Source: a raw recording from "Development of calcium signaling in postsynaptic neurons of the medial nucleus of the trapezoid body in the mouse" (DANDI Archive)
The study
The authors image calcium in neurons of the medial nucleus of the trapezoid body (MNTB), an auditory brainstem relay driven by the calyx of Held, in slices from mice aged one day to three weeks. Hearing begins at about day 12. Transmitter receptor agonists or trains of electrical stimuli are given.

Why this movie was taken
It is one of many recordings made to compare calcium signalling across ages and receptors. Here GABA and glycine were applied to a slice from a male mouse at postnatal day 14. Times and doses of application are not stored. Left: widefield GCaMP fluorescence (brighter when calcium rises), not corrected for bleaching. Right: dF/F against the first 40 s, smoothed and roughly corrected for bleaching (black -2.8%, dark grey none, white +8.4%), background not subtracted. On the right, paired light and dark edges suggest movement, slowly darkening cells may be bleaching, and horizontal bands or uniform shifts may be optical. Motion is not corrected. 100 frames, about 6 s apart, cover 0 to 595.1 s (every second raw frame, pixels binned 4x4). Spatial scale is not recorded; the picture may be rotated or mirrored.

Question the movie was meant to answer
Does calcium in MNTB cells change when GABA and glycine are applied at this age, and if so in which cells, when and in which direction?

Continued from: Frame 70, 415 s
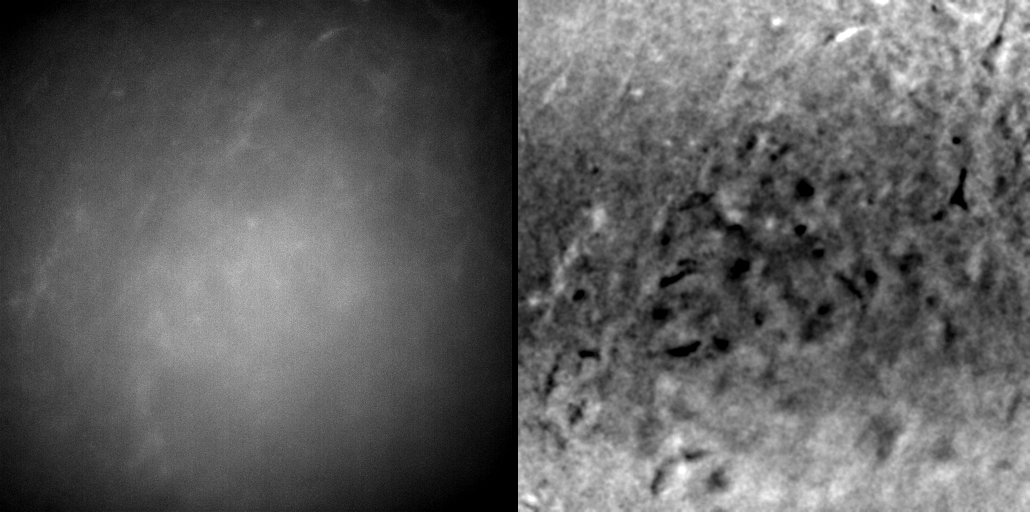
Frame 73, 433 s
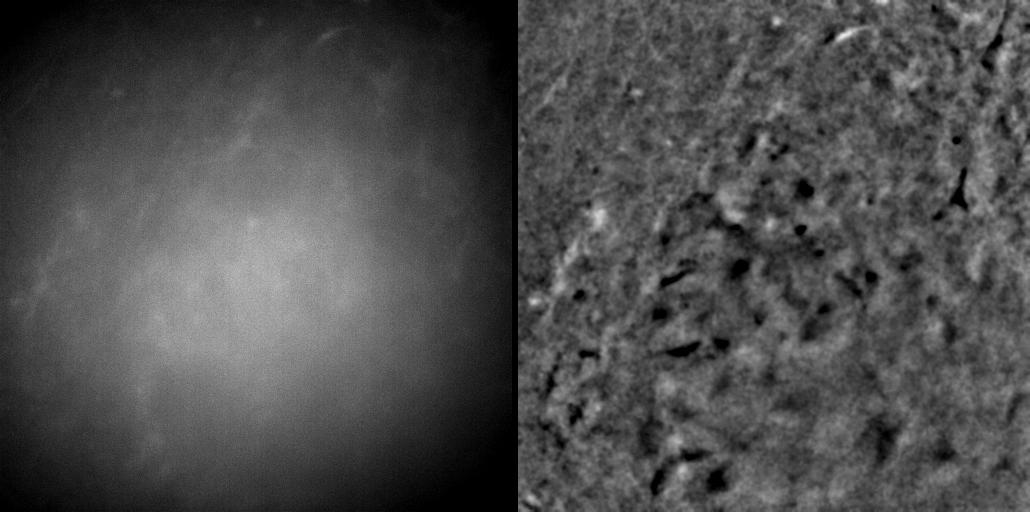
The MNTB neurons stay quiet as the second banded brightening ebbs, and I still see no calcium change that I can assign to GABA or glycine. The extra light weakens a little by 421 s, more by 427 s, and is gone by 433 s. This roughly 18 s decline is slow enough for neurons or glia to be pumping calcium out, but somata, processes and cell-poor neuropil on both sides of the cluster fall together. The cluster itself holds steady or lightens very slightly, so one shared calcium decay does not fit, and an optical cause remains more likely.

The dark bodies in the cluster, the streak on its flank and the branched cell keep their size and outlines, so drift is minimal. Bodies below the cluster darken again only as the band's light leaves them. If any dark bodies reflect inhibition, they show no recovery here; accumulated focus loss and bleaching explain such persistence more simply. A strong depolarising rise in cluster somata should have been visible.

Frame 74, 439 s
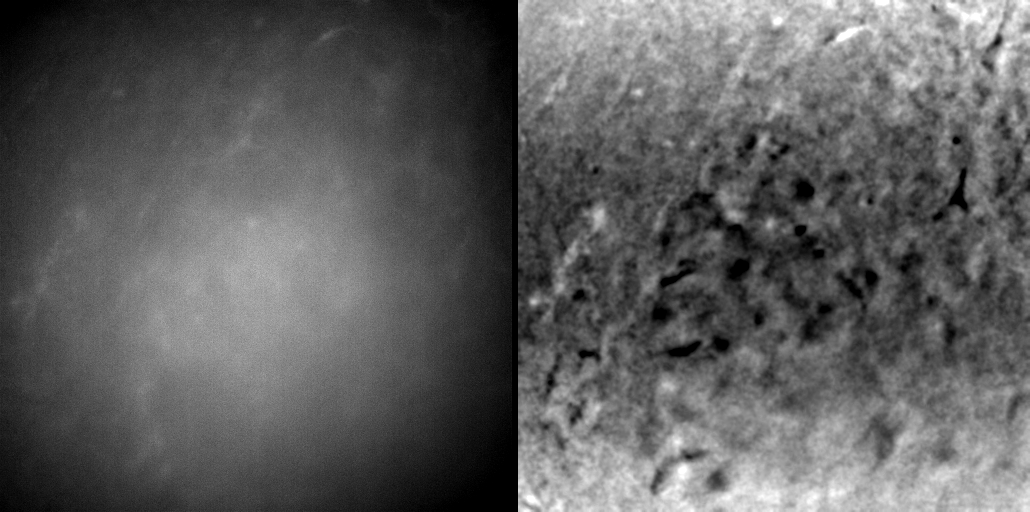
The MNTB neurons show no calcium response that I can assign to GABA or glycine. Within one 6 s step the banded brightening returns for a third time in under a minute, lifting somata, processes and cell-poor neuropil together on both sides of the cluster, so it still looks optical.

This time the cluster also darkens slightly, and a few of its small bodies stand out more strongly. Chloride-mediated inhibition could lower somatic calcium, but the neuropil between the bodies darkens too, and the affected strip extends past the cluster on either side. The shift is also small and mirrors the slight lightening seen as the last band ebbed. Uneven illumination or readout therefore explains it better than inhibition.

The elongated dark processes and the branched cell keep their places and outlines, so the slice barely moves. No soma brightens on its own, which argues against a strong depolarising response here.

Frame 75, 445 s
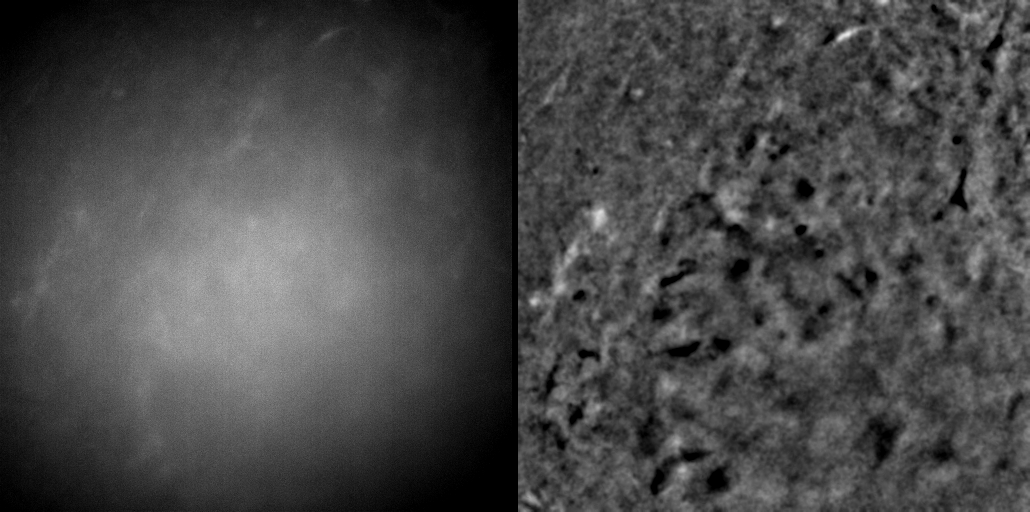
The MNTB neurons come out of the third banded brightening with their calcium pattern unchanged, so there is still no response that I can assign to GABA or glycine. Somata, processes and cell-poor neuropil on both sides of the cluster lose the extra light together within one 6 s step, whereas the two previous episodes took about 12 and 18 s to fade. Calcium clearance can vary with load, but such different decays in the same tissue, with no soma lagging behind, fit an optical cause better.

The cluster's neuropil lightens slightly as its surroundings fall, which supports reading its darkening at 439 s as uneven illumination or readout rather than inhibition. Its dark bodies and elongated processes keep their size and outline, as does the branched cell, so drift is minimal. These cells neither regain nor lose calcium visibly; accumulated focus change and bleaching probably still account for their darkness.

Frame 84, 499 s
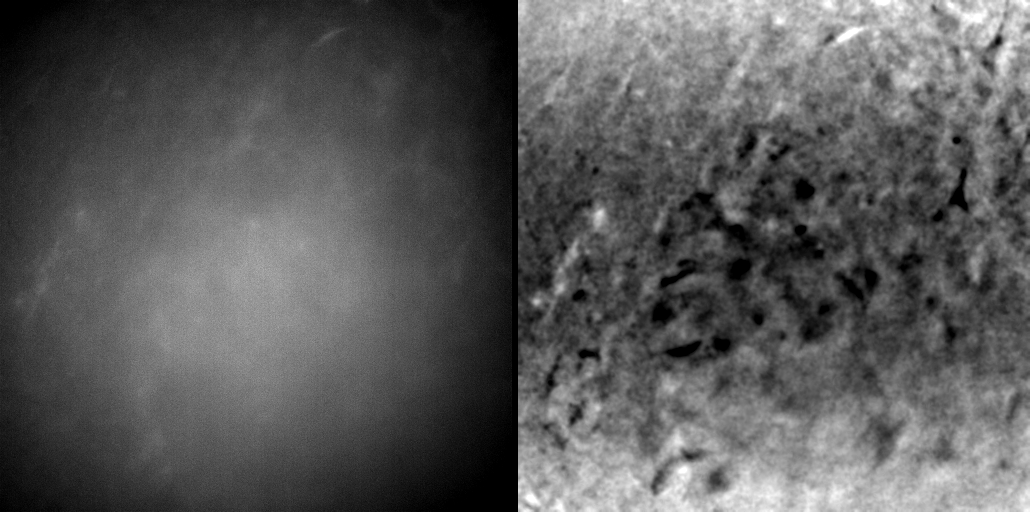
The MNTB neurons still show no calcium response that I can assign to GABA or glycine, although the banded brightening now recurs in varied strengths. It is moderate at 457 s, gone by 463 s, faint at 469 s, gone again by 475 s, then builds from weak at 493 s to strong at 499 s. A stepwise build like this could suit tissue taking up calcium, but somata, processes and cell-poor neuropil rise together along the old borders. Tissue beside the cluster, at the same level, stays dark with it, so a readout or illumination fault still fits better than neuronal activity.

The cluster dips by about 0.7% as the bands appear at 457 s and by about 0.4% at 499 s, but it is almost as low at 469 and 475 s, when they are faint or absent. These dips are therefore not simply the bands' counterpart. Inhibition could lower somatic calcium, but the neuropil between the bodies and the cell-poor tissue beside the cluster dip too, so field-wide fluctuation in light is more likely. The dark bodies, flank streak and branched cell keep their outlines, so the slice barely moves over these steps, and no soma brightens on its own, as strong depolarisation would require.

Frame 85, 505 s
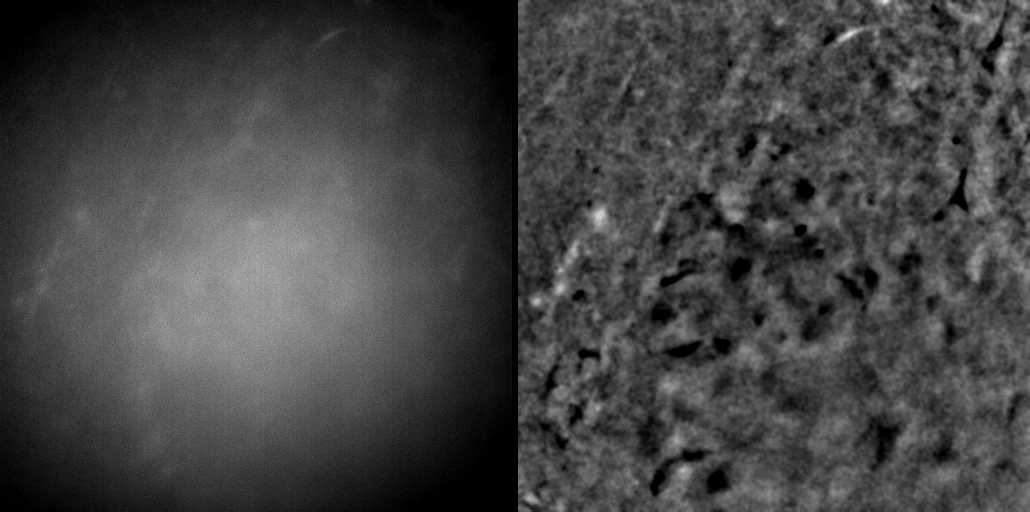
The MNTB neurons emerge from the strong banded brightening with their calcium pattern unchanged, so there is still no response that I can assign to GABA or glycine. The brightening built over about 12 s but is gone within one 6 s step, from somata, processes and cell-poor neuropil together. A calcium load in neurons or glia usually does the reverse, entering quickly and clearing more slowly, and no cell is left glowing, so an optical or readout cause gains support.

The cluster's neuropil lightens slightly at the same moment, as does the tissue beside it at the same level. This matches the earlier recoveries and makes release from inhibition unlikely. The cluster's dark bodies, the flank streak and the branched cell keep their places and outlines, so drift is minimal. Bodies below the cluster look darker only because the added light has left them. A strong depolarising rise in cluster somata should have been visible; a small inhibitory fall could be hidden.

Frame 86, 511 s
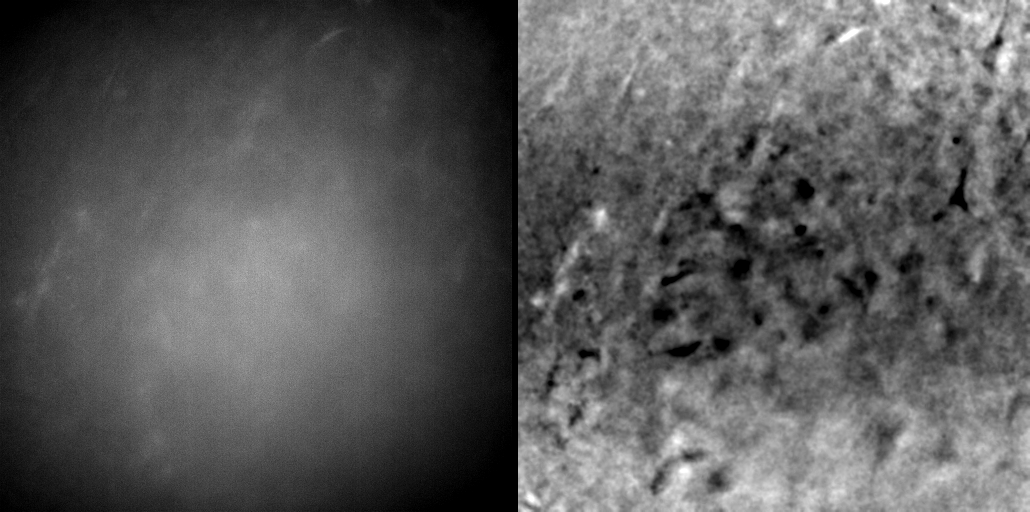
The MNTB neurons show no calcium change that I can assign to GABA or glycine as the banded brightening returns at strength within one 6 s step. Calcium could rise this fast in neurons, but somata, processes and cell-poor neuropil brighten together on both sides of the cluster, and no soma stands out from its surroundings. An optical or readout cause therefore remains more likely.

The cluster also lightens slightly, by about 0.25%, and the cell-poor tissue at the same level on both flanks does the same. The earlier strong band came with a darker cluster, so inhibition timed to the bands becomes still harder to support. The cluster's dark bodies, elongated processes and the branched cell keep their outlines, although the slice slips sideways by a small fraction of a soma's width. Bodies below the cluster look paler because light is added over them, not because they regain calcium. A strong depolarising rise in cluster somata should have shown; a small inhibitory fall could still be hidden.

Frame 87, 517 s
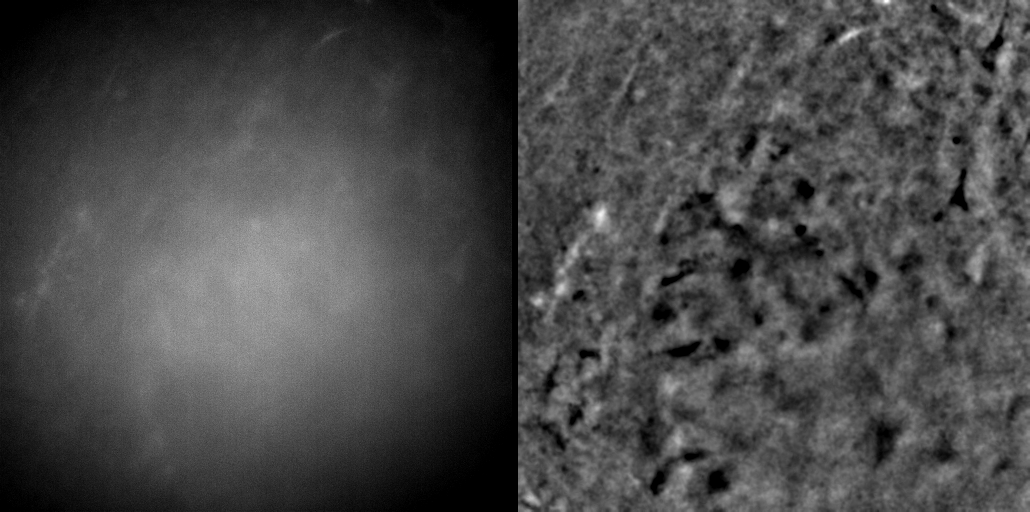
The MNTB neurons return to the same calcium pattern they had before the latest banded brightening, with no response that I can assign to GABA or glycine. Somata, processes and cell-poor neuropil above and below the cluster lose the added light together within one 6 s step. Neurons can clear a small calcium load that quickly, but different cells and neuropil would be unlikely to finish in unison with no soma lagging, so an optical or readout cause still fits better.

The cluster's dark bodies, its flank streak and the branched cell keep their outlines, while the neuropil between them holds nearly level, so neither fresh inhibition nor release from it is visible. Bodies below the cluster regain contrast only as the overlying light goes. The persistent darkness probably still reflects accumulated focus change and bleaching. A strong depolarising rise should have been visible in the cluster, but a small inhibitory fall could remain hidden.

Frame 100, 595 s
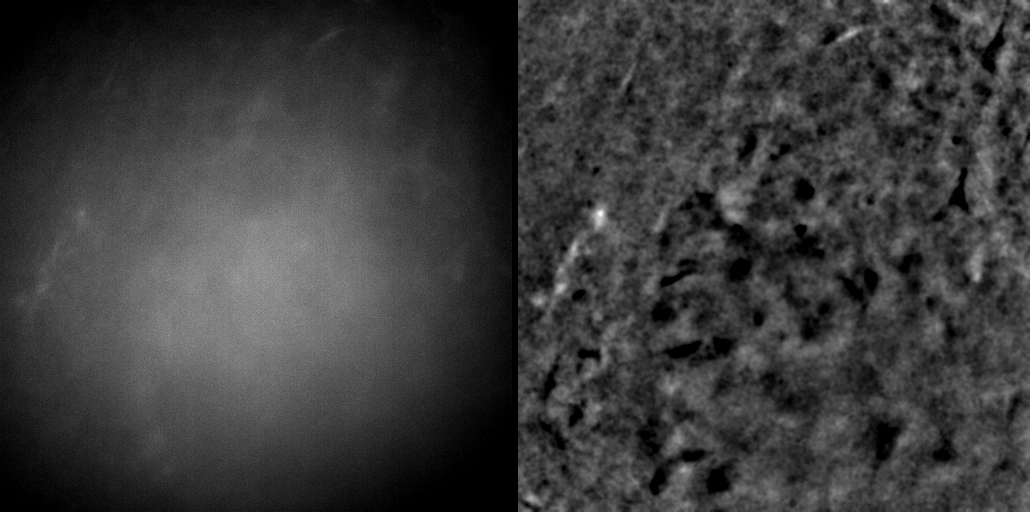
The MNTB neurons finish the recording without a calcium rise or fall that I can assign to GABA or glycine. The banded brightening returns most strongly at 547 s and more weakly at 571 and 583 s, mainly above and below the cluster, and is gone at 595 s, again shared by somata, processes and cell-poor neuropil.

The field also darkens by about 0.5% between 547 or 553 and 559 s and stays slightly low, and the cluster's dark bodies and the neuropil between them look a little deeper. Late inhibition could lower calcium this way, but cell-poor tissue darkens as well and no group of somata leads, so uneven light is more likely. Because the bleaching correction ties these last 40 s to zero, it could also hide a sustained change shared by the field. The dark bodies, long processes and branched cell keep their outlines while the tissue creeps partly back, and the small body and process outside the cluster sharpen further.

Over the whole movie, no strong depolarising response appears across the somata. That fits inhibitory or shunting chloride currents at P14, but without application times it cannot prove them, and small decreases or brief transients may have been missed.

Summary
MNTB principal neurons relay calyx of Held input as glycinergic inhibition and themselves receive glycinergic and GABAergic input, the GABA share declining with age (PMC4114201). Their response depends on internal chloride: high chloride can allow depolarisation and calcium entry, whereas mature chloride export favours inhibition or shunting. At P14, I expected little calcium rise.

The cells showed no shared calcium response that could be assigned to the drugs from 0 to 595 s. What changed was which cells lay in focus. Initially bright bodies, typically 5% brighter than their surroundings, kept under 1% of that excess by about 192 s and almost none by the end, while other bodies and processes appeared. Field brightness fell only about 14% over the movie, so bleaching alone cannot erase them; loss of focus is likelier. The tissue crept sideways throughout. It also slipped abruptly from about 258 s and returned by about 301 to 307 s, while the whole field lightened by about 1%. Banded brightenings (including 18, 54, 132, 168 and 240 s, then often from 391 s to 583 s) crossed cells and neuropil along fixed straight borders, so they were probably optical.

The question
This movie answers only partly. No strong, shared calcium rise appears, and no fall can be assigned to GABA or glycine. The central bodies lose definition as they darken by 204 s, so loss of focus explains this better than inhibition.

A large response would be visible in this kind of recording: in another from the set, DHPG at P7 raises somata and neuropil together by about 16% over a minute and for about three minutes. The lightening of about 1% at 264 to 295 s is the only candidate with a drug-like time course. It is far smaller, equals that of cell-poor tissue and coincides with the slip, so a bath or focus disturbance is likelier.

Absence of a large rise fits inhibitory or shunting chloride currents, but also neurons the drugs did not reach or cells no longer in focus. It does not show a developmental switch: three recordings with GABA and glycine at P1 to P3 show no sharp rise across most somata either, only slow field-wide changes and, at P3, one steadily brightening body. Application times and a positive control in this slice are missing. The bleaching correction could hide a sustained change, and small decreases and brief transients cannot be excluded.

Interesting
1. A small body and its process outside the cluster's flank brighten steadily from about 150 s to the end, reaching over 5% above their surroundings. One cell, perhaps a neuron or glial cell, could be accumulating calcium, but it also sharpens in the unprocessed image and its neighbours follow, so focus is more likely. Confidence in calcium is low. Z-stacks with a calcium-insensitive marker would test this.

2. The slip at 258 to 301 s could mark a solution change, which would help to date the drugs, but this is a guess. Chloride and water entering through GABA and glycine receptors might also move tissue by swelling it, though the return within about 12 s suits a mechanical cause better. Timed applications with receptor blockers and vehicle controls, tracking depth, could separate them.

3. Glycine receptors also sit on the mature calyx, where chloride efflux depolarises the terminal and raises its calcium (PMC4186306). A small diffuse rise could therefore be presynaptic if the terminals carry the indicator, which is not known here. Confidence is low; indicator restricted to the principal neurons or to the calyx would tell.

